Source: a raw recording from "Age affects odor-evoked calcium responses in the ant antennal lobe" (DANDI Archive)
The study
The authors image odour-evoked calcium signals in the antennal lobe of living clonal raider ants (Ooceraea biroi), comparing ants about two weeks old (nurse-like) with ants about two months old (forager-like). Stimuli are five general odorants, two alarm pheromones or paraffin oil solvent, with odours at 3% or 48%.

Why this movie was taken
It is one trial of many, not chosen for what it shows. A 61-day-old clonal line B worker (ObirOrco-QF2, 15xQUAS-GCaMP6s, ie1-DsRed) received 3% ethylpyrazine, a general odorant, triggered from 2.4 to 7.4 s. GCaMP6s reports calcium in Orco-positive olfactory sensory axons in the glomeruli. Two-photon, right antennal lobe; up is lateral, right anterior. Top row: mean of 4 planes 25-70 µm deep; bottom row: mean of 4 planes 85-130 µm deep. Left: fluorescence, contrast set separately per row. Right: dF/F against the first 3 volumes (dark grey no change, brighter a rise, darker a fall). 40 volumes, 1.21 s apart, 0-47.18 s; 0.385 µm per pixel. Only 8 of 33 planes are used, so some glomeruli are missed. Planes are aligned in x and y only; depth motion can cause flicker or mottling, and bleaching slow dimming; neither is corrected.

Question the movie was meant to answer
Does fluorescence in the lobe change around the odour period, and if so where, when and in which direction, as distinct from motion or bleaching?

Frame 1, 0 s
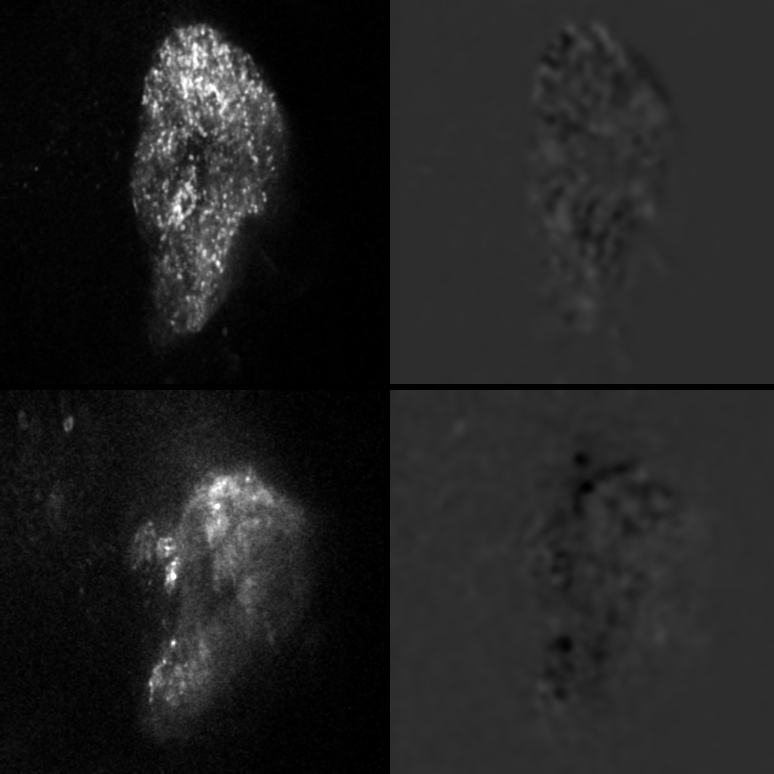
The Orco-positive olfactory sensory axons are at rest, about 2.4 s before the ethylpyrazine trigger. Their cell bodies lie in the antenna, and the axons end in the antennal lobe, where they contact projection neurons and local interneurons inside glomeruli. In insects generally, neurons expressing the same receptor converge on one glomerulus, so an odour is represented by which glomeruli are activated. When an odorant opens receptor-Orco channels, spikes reach the terminals and calcium enters through voltage-gated channels; GCaMP6s reports that presynaptic calcium, rising within about a second and decaying more slowly. The trial asks which terminals, if any, respond to 3% ethylpyrazine in this forager-aged ant.

Resting GCaMP6s already outlines the lobe: dense puncta, probably axon varicosities and terminals, fill the shallow neuropil, while the deeper planes show brighter lateral and medial territories and a small separate cluster on the posterior side. No glomerulus-sized region stands out in dF/F. The shallow lobe has only fine mottling, and a few dark spots and a curved line along the deep lobe's lateral edge and medial end lie near bright structures. As this volume belongs to its own baseline, these probably reflect slight movement between the first volumes rather than inhibition.

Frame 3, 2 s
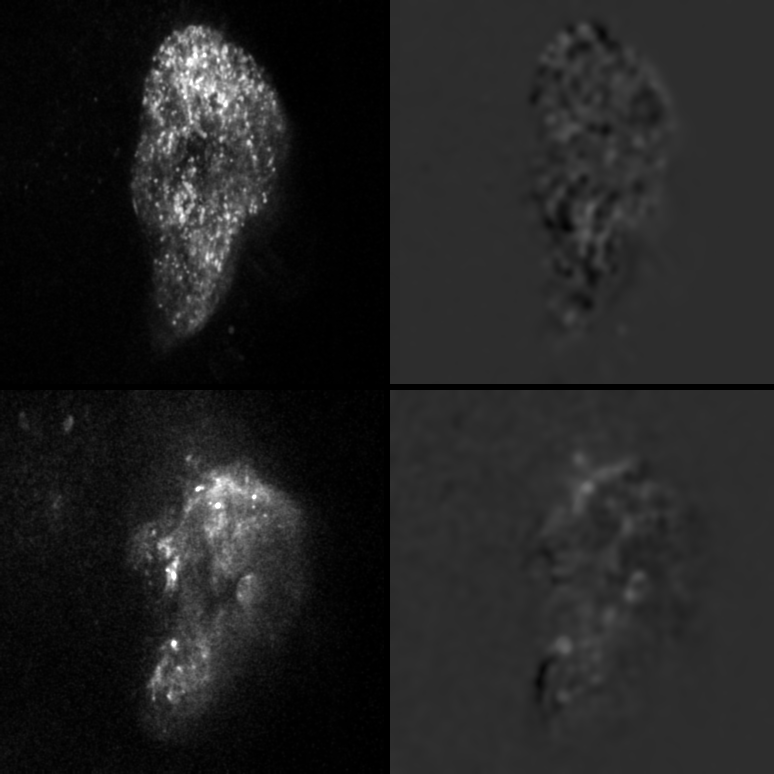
The sensory terminals show no convincing odour response yet. This volume begins just as the trigger opens, so ethylpyrazine has had almost no time to reach the antenna, evoke spikes and load the axon terminals with calcium, and GCaMP6s would lag further.

The deep lobe has instead probably shifted slightly in depth. The lateral-edge line and medial spot that were dark at the start are now bright in the same places, while the posterior rim of the medial territory has turned dark beside brighter puncta. Lateral puncta and a rounded, glomerulus-like body in the anterior half of the deep lobe also look sharper, as if entering the sampled planes. Gains outnumber losses: about 15% of the deep neuropil is over 10% brighter and only about 1% is that much dimmer. One-sided brightening can therefore arise in this lobe without the odour. Spontaneous calcium entry in the rounded body cannot be excluded, but the reversal of the same edge structures favours movement. Because this volume is also part of the baseline, these shifts mark the flicker that a real response must exceed.

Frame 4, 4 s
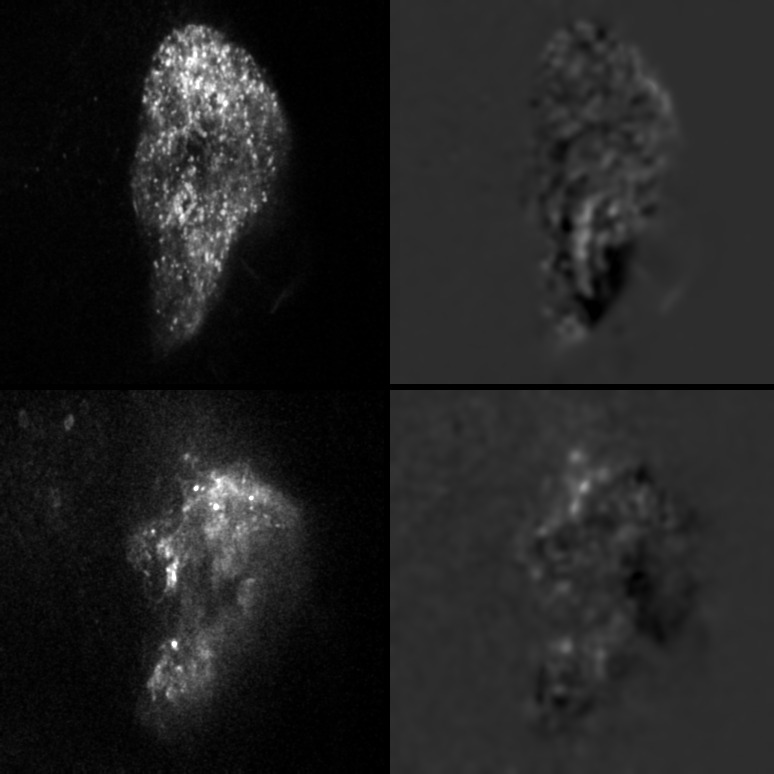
The ethylpyrazine trigger has been open for about a second, yet the sensory terminals show no isolated, glomerulus-shaped calcium rise. Instead the lobe itself appears to have moved. In the shallow neuropil, the medial tip loses over 20% of its signal in a wedge along its anterior margin, beside a bright streak. Thin, curved fibres, possibly tracheae or sheath, come into view just outside the lobe, as expected if tissue has shifted in depth.

A crescent along the shallow lateral-anterior rim gains about 20-25%. Its onset suits an odour response, but it hugs the lobe's outline instead of filling a rounded glomerulus, so a small outward shift of the edge is likelier. Near the shallow posterior edge, a compact spot has begun to dim, by about 13%.

Deep down, the anterior flank darkens by about 20%, including the rounded body, while puncta on the posterior-lateral edge brighten. That fading so soon after the trigger weakens the idea that the body's earlier brightening was a calcium rise. Odours can suppress some insect receptor neurons, but losses that follow tissue margins and pair with gains fit displacement better. Whether the odour provoked the movement, perhaps through muscle activity, is a guess.

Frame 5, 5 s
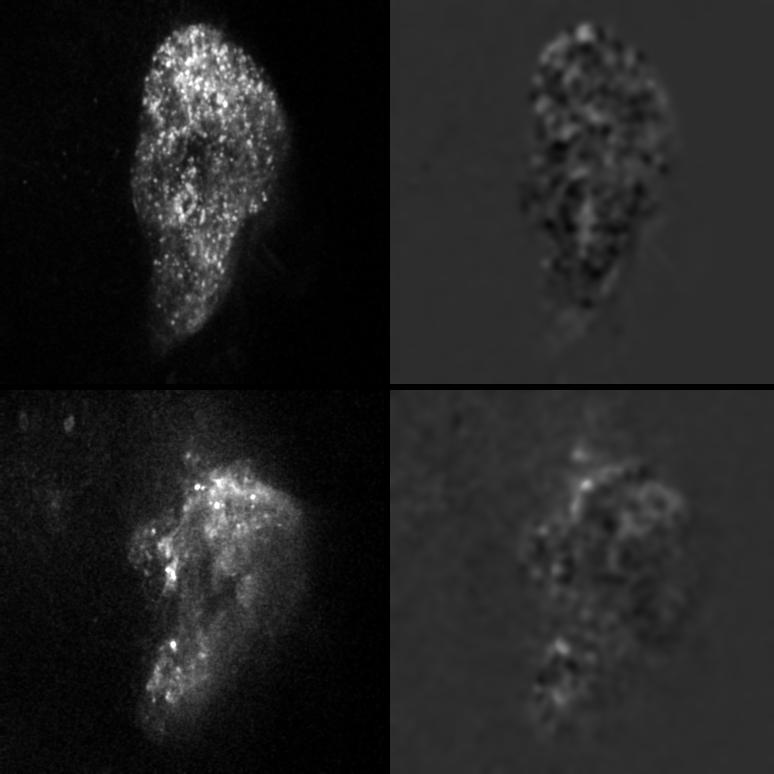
The lobe has largely moved back towards its baseline position in the shallow neuropil, where the dark wedge at the medial tip has almost filled in, its bright streak has weakened and the fibres outside the lobe have faded. The deep anterior flank has also recovered. Such broad losses reversing within one volume support a brief tissue displacement over odour inhibition.

With the odour on for about 2.4 s, the deep lobe is also brighter than baseline almost everywhere: its mean is up about 6%, and nearly a third of its area has gained over 10%. The gain includes a weak, ring-like rise of about 14% in the lateral-anterior territory. In many insects, sensory terminals concentrate in the outer shell of a glomerulus, so calcium entry there could make such a ring. Puncta at the shallow lobe's lateral pole brighten too. This is the most response-like volume so far, but much of the deep pattern was already building when the trigger opened, and it is strongest along the posterior-lateral edge. A depth shift is therefore likelier; a response should outlast the flicker.

Two shallow changes did not reverse with the lobe: the rim crescent still gains about 15%, and the compact posterior spot remains about 16% dim.

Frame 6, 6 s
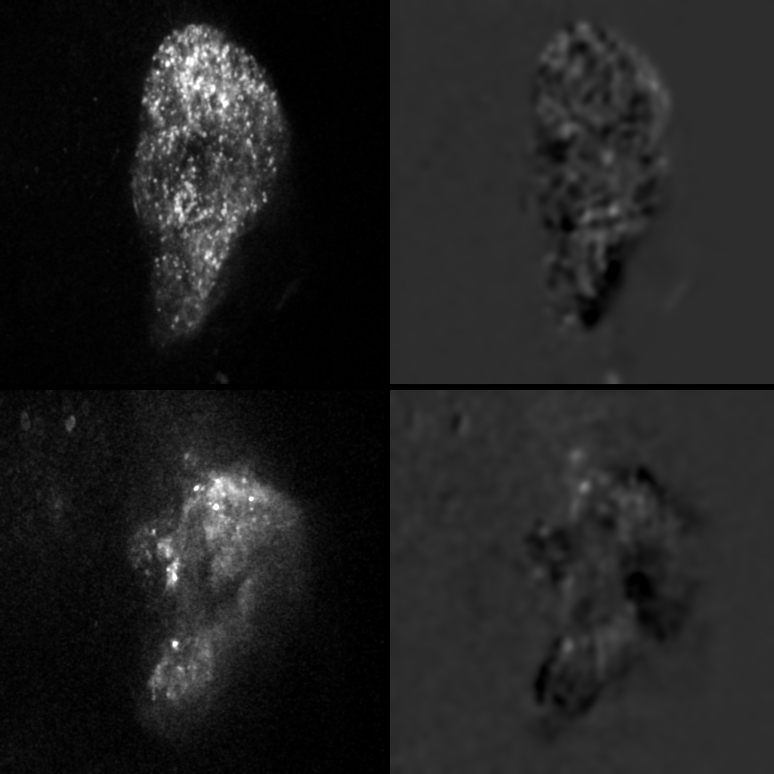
The lobe has been displaced again, about 3.6 s into the ethylpyrazine trigger, and the sensory terminals still show no clear calcium response. The shallow medial tip has again lost signal in a wedge along its anterior margin, while fibres just outside the lobe brighten. The deep anterior flank, including the rounded body, darkens along with them. This is nearly the pattern seen at 4 s, so the movement recurs rather than being a single brief event. Repeated muscle or gut movement could cause it, but that is a guess.

The broad deep gain of the last volume has gone: the deep mean fell from about 6% above baseline to 3% below in one volume, with the odour still on. The candidate ring in the lateral-anterior territory has broken into a weak, diffuse rise beside a dark margin. Sustained odour-driven calcium should have held or grown there, so the case for a response weakens, although movement could mask a small one. The shallow rim crescent does persist, still tracing the lobe's edge.

The compact spot near the shallow posterior edge is now over 20% dim. Its loss continues through displacement and recovery, so it does not simply follow the rapid swings; slow inhibition or a bright structure drifting out of the planes could explain it. The deep posterior cluster has also begun to dim slightly.

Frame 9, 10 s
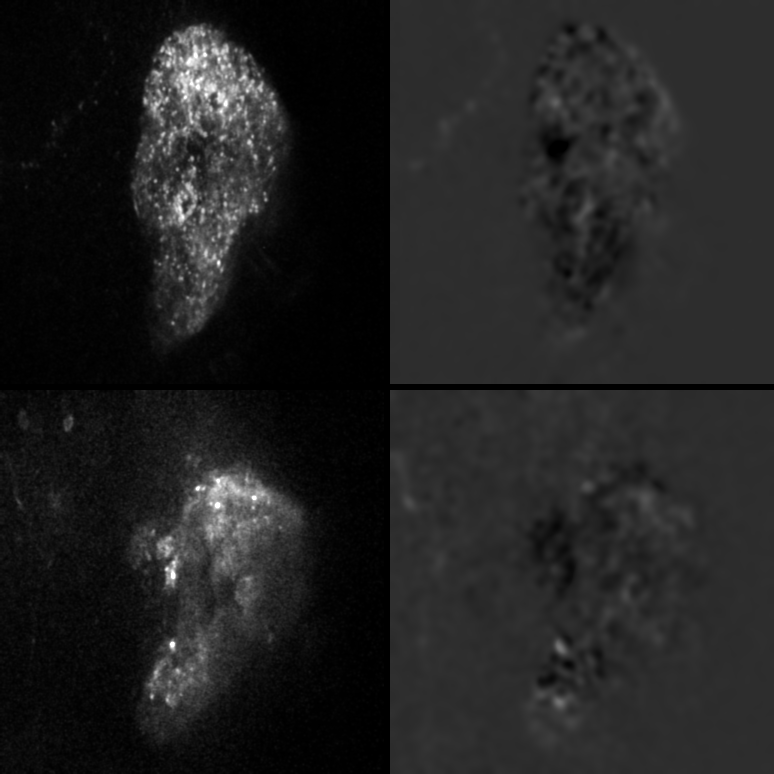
The ethylpyrazine trigger closed at 7.4 s, and the sensory terminals still show no glomerulus-shaped calcium rise. The deep medial territory brightened briefly near the end of the trigger, but the gain was gone one volume later. GCaMP6s usually decays more slowly than that, so movement is the likelier cause.

The lobe held its displaced position until about 8 s, then shifted again. The deep anterior flank recovered, the rounded body reappeared, and the shallow medial wedge broke into mottling. The lobe has not simply returned to baseline, because beaded, fibre-like structures now appear outside its posterior side and the medial territory has paired bright and dark puncta.

Three changes follow a different course. The crescent at the shallow lateral-anterior rim has held a gain of about 15-20% since 4 s; this suits an odour response in timing, but it still traces the lobe's edge. The compact spot near the shallow posterior edge, dim since 4 s, has deepened to nearly 30% below baseline while the anterior margins recovered, and the deep posterior cluster is about 11% dim. Odour suppression of those axons is possible, but the newly visible posterior fibres make a shift in depth at least as likely.

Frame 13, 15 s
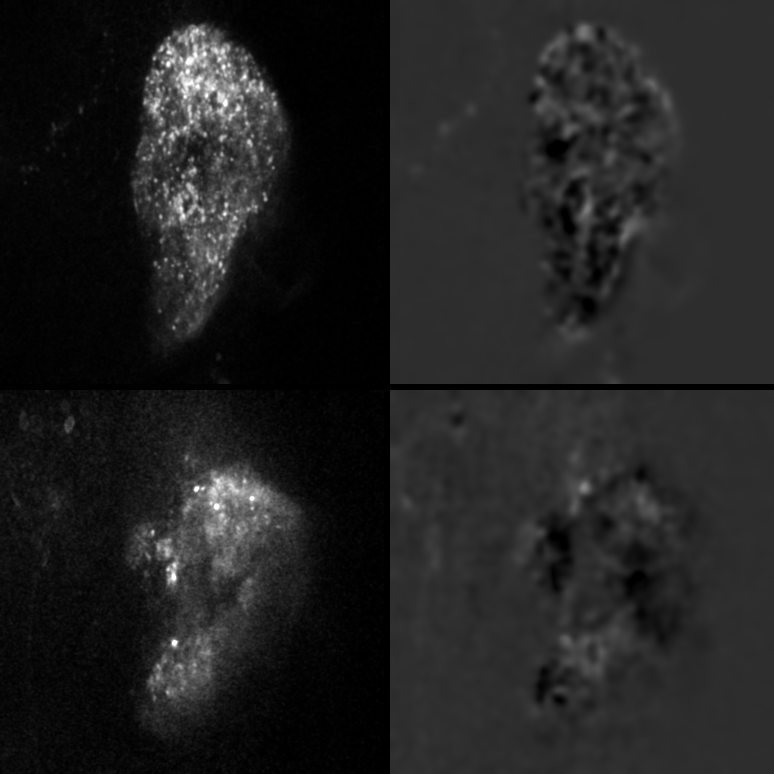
About 7 s after the trigger closed, the sensory terminals still show no rise that can be assigned to ethylpyrazine; the lobe keeps shifting in depth instead. The deep anterior flank darkened at about 11 s, largely recovered a volume later, then darkened again and stayed dark, with the rounded body reduced to a thin crescent. Axonal calcium imaged with GCaMP6s would be unlikely to reverse so abruptly over so broad a region.

The diffuse gain in the lateral-anterior territory has reappeared at roughly 10%, without clearly following the flank's swings. The medial territory gains on its anterior-lateral side while losing posteriorly. At the shallow lateral-anterior rim, the crescent still gains nearly 20%. Its duration would suit slow GCaMP6s decay, but its confinement to the lobe's outline, while structures remain displaced beyond the medial tip, favours a shifted edge.

The posterior cluster is about 15% dim but now has a faint bright posterior rim, which favours displacement over suppression. The compact shallow loss has reached about a third; slow inhibition there is not excluded, but the stronger mottling throughout the shallow neuropil suggests the lobe is held away from its baseline position.

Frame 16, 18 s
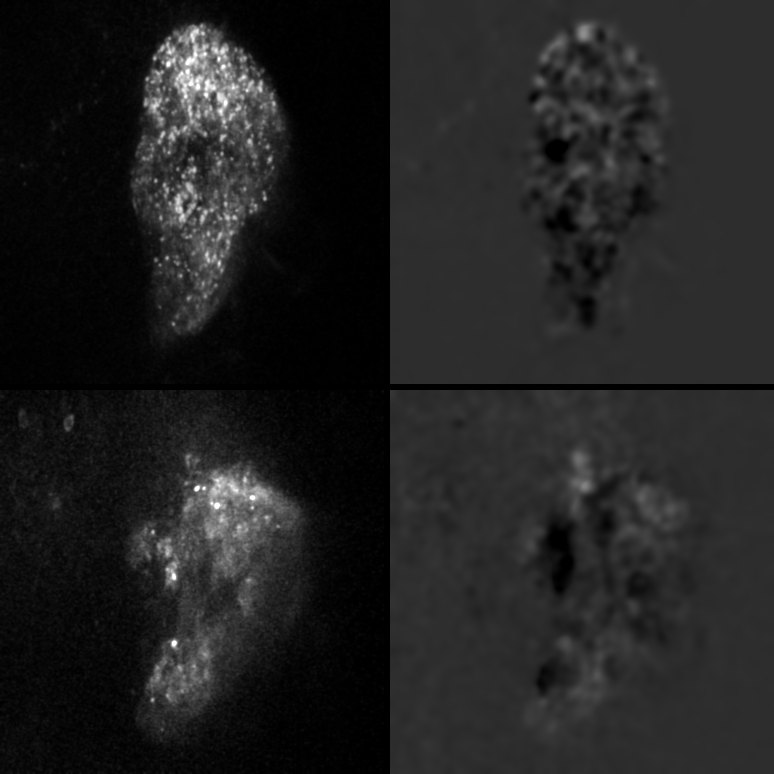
The lobe shifted in two steps between 16 and 17 s, and the sensory terminals still show no rise that can be tied to ethylpyrazine, about 10 s after the trigger closed. The shallow neuropil moved first: at 16 s the rim crescent lost about half its gain, the bright medial streak vanished, and structures beyond the medial tip mostly left the sampled planes. The crescent's simultaneous loss with structures outside the neuropil favours a shifted edge over decaying calcium. The deep anterior flank stayed dark through 16 s, then largely recovered within one volume as the rounded body reappeared and a beaded strand at the deep lobe's posterior-lateral edge brightened, as if carried into the sampled planes.

The lateral-anterior territory's gain became more compact, almost ring-like, while the flank recovered. A glomerulus with late calcium activity is possible, but appearing this long after the odour, it is more likely a different depth of the neuropil or spontaneous activity.

The posterior cluster's anterior side, now over 20% dim, and the compact shallow spot, nearly 40% dim, remain dark through this shift. Slow suppression cannot be excluded, but lasting displacement of bright terminals would look the same.

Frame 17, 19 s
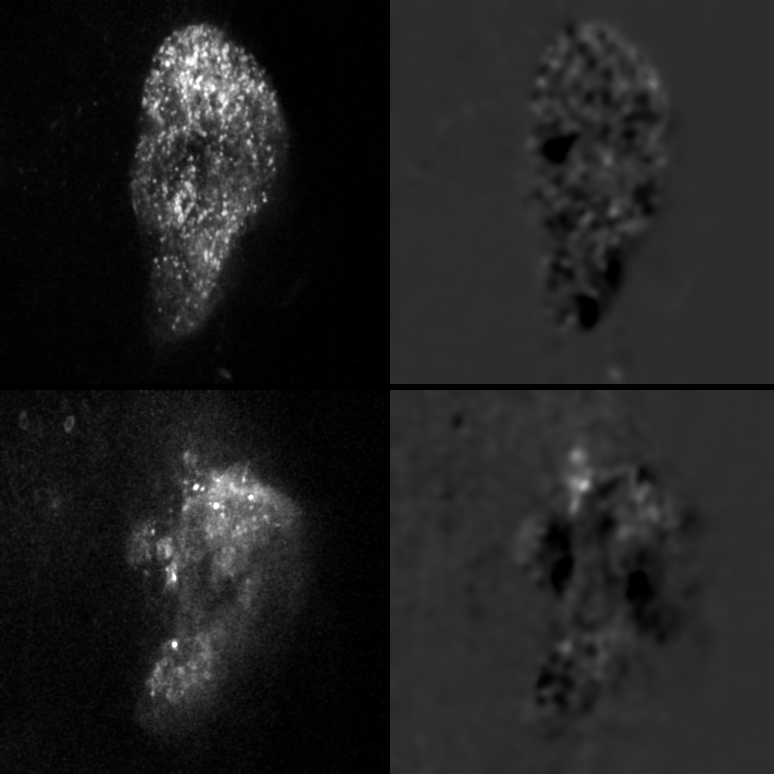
The lobe has swung back into its displaced position within one volume, about 12 s after the trigger closed, and the sensory terminals still show no odour-linked calcium rise. The deep anterior flank has darkened again, with the rounded body fading into the surrounding neuropil, while the shallow medial tip loses signal along its anterior margin and the anterior-lateral rim brightens slightly. A small structure also appears just beyond the medial tip, as if carried into the sampled planes. This repeats the pattern at 4 and 6 s, so recurrent movement, perhaps muscular, remains the best explanation.

The near-ring in the deep lateral-anterior territory has broken into patches, which weakens the idea of late activity in one glomerulus. The beaded strand brightens further while the posterior cluster pairs a bright posterior rim with a dark anterior side, again favouring displacement. The compact shallow loss has broadened and still outlasts these swings; slow suppression there remains possible but untested.

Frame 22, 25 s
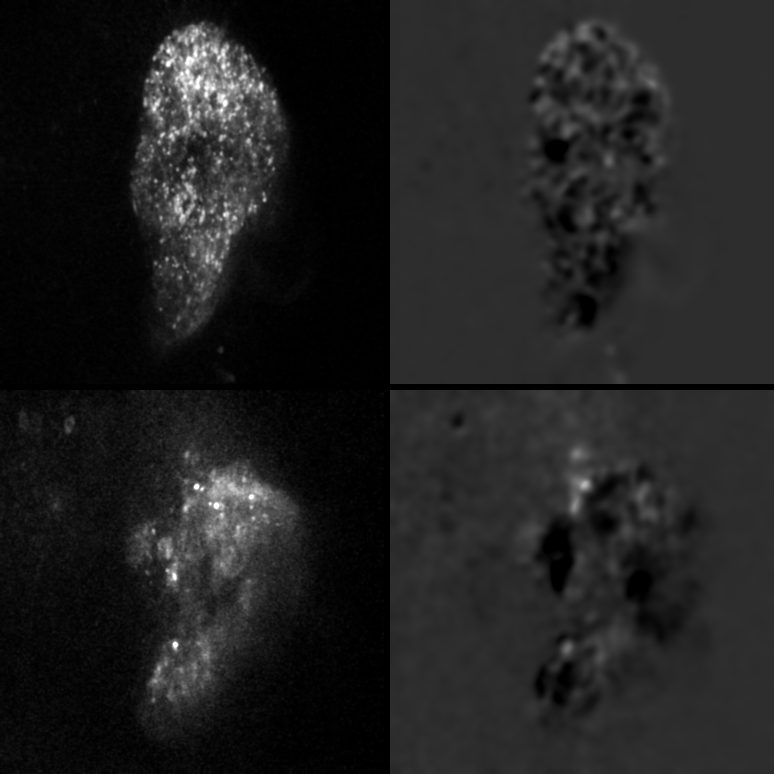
The sensory terminals still show no rise attributable to ethylpyrazine about 18 s after the trigger closed, and the deep lobe stayed away from its baseline position throughout this interval. Its anterior flank remained about a quarter dimmer than baseline, without the rapid recoveries seen earlier. Bleaching may add slow dimming, but it would not explain the beaded strand at the posterior-lateral edge, which stays bright, or the mixed gains in the lateral-anterior territory, which remain patchy and never re-form a ring.

The shallow neuropil now shows a slow gradient: puncta at its lateral pole have gained roughly a third, while its medial third has fallen about 10%. Opposite trends at the two ends suit a gradual tilt better than bleaching or odour-driven calcium. The medial tip also moved separately from the deep lobe. Its dark anterior margin thinned beside a bright streak at 21-22 s, then returned by 25 s while the deep flank barely changed, so the tissue probably tilts or deforms as well as shifting.

The compact shallow loss has shrunk back to a rounded spot, so its broadening at 19 s was not progressive suppression. The posterior cluster's loss is more solid; lasting inhibition there remains possible, but sustained displacement is likelier.

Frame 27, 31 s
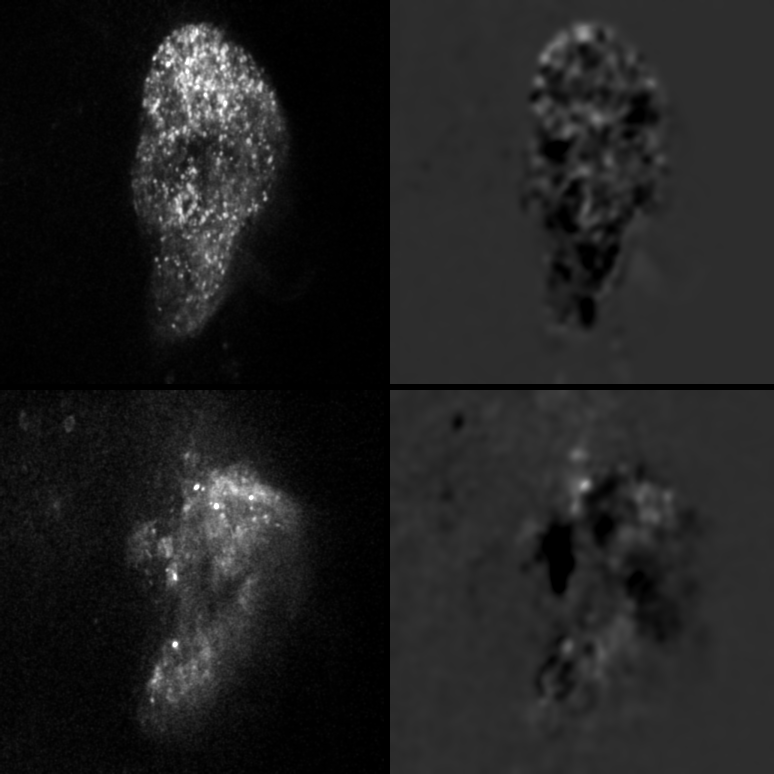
The sensory terminals still show no ethylpyrazine-linked calcium rise about 24 s after the trigger closed, while the deep lobe continues to shift. Its anterior flank darkened most at 27 s, partly recovered by 29 s and then dimmed moderately again. The beaded strand faded during the recovery and partly returned, as expected if tissue moved through the sampled depths.

The gain in the lateral-anterior territory condensed into a cluster of patches from about 28 s and persisted through the flank's renewed dimming. Late spontaneous activity in one glomerulus is possible, but neuropil held at a new depth is likelier, and the delay argues against an odour response.

The medial territory's dark interior broke into bright and dark puncta by 29 s and is now a thin patchy loss, which does not suit steady suppression. The posterior cluster's loss has deepened to about 30%, in a slow decline that does not reverse with the flank. The compact shallow spot has become irregular but has been level at nearly 40% since about 17 s. The lobe as a whole has dimmed by only several per cent, so bleaching alone cannot explain either local loss.

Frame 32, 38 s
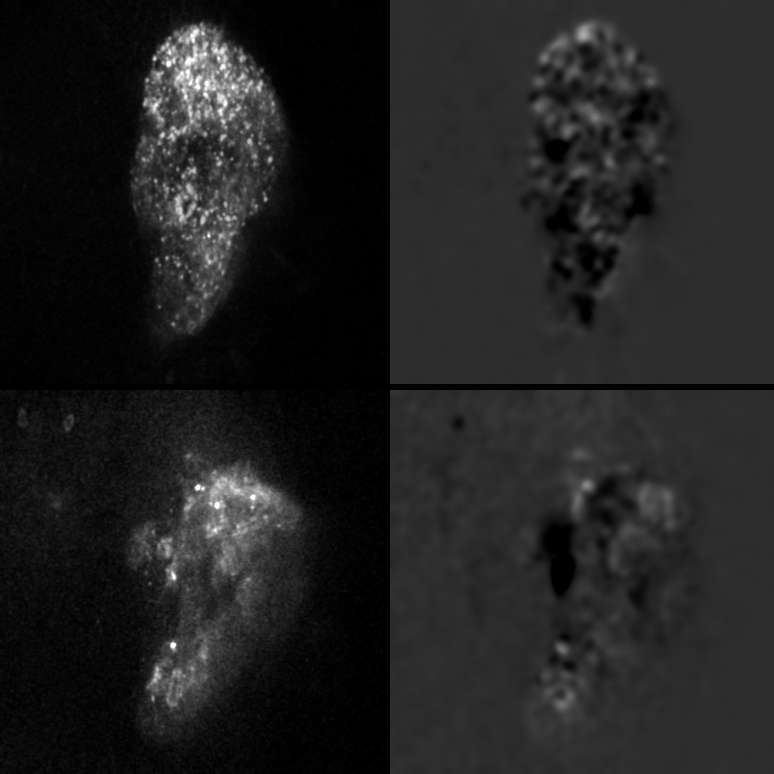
The sensory terminals still show no ethylpyrazine-locked calcium rise 30 s after the trigger closed, and the deep lobe keeps moving through the sampled depths. The anterior flank was dark at 33 s, eased slightly by 35 s, darkened again at 36 s and has now largely recovered. The medial territory switched from a dark interior at 33 s to bright puncta two volumes later, became mixed, then brightened at its medial end. Such quick reversals suit displacement better than GCaMP6s kinetics.

The lateral-anterior gain has held through these swings and is now a compact, glomerulus-sized patch, about 20% above baseline. Late spontaneous activity there is possible, but a lasting depth offset is likelier. A fainter rounded gain on its medial side varies by only a few per cent, too weakly to separate activity from the same movement.

The posterior cluster's anterior side and the compact shallow spot stay over 30% and nearly 40% dim, respectively. The whole lobe is only about 3% dimmer than baseline, so bleaching can explain little of these losses. Slow suppression remains possible: the shallow spot began dimming early in the odour period, although it has shown no recovery since.

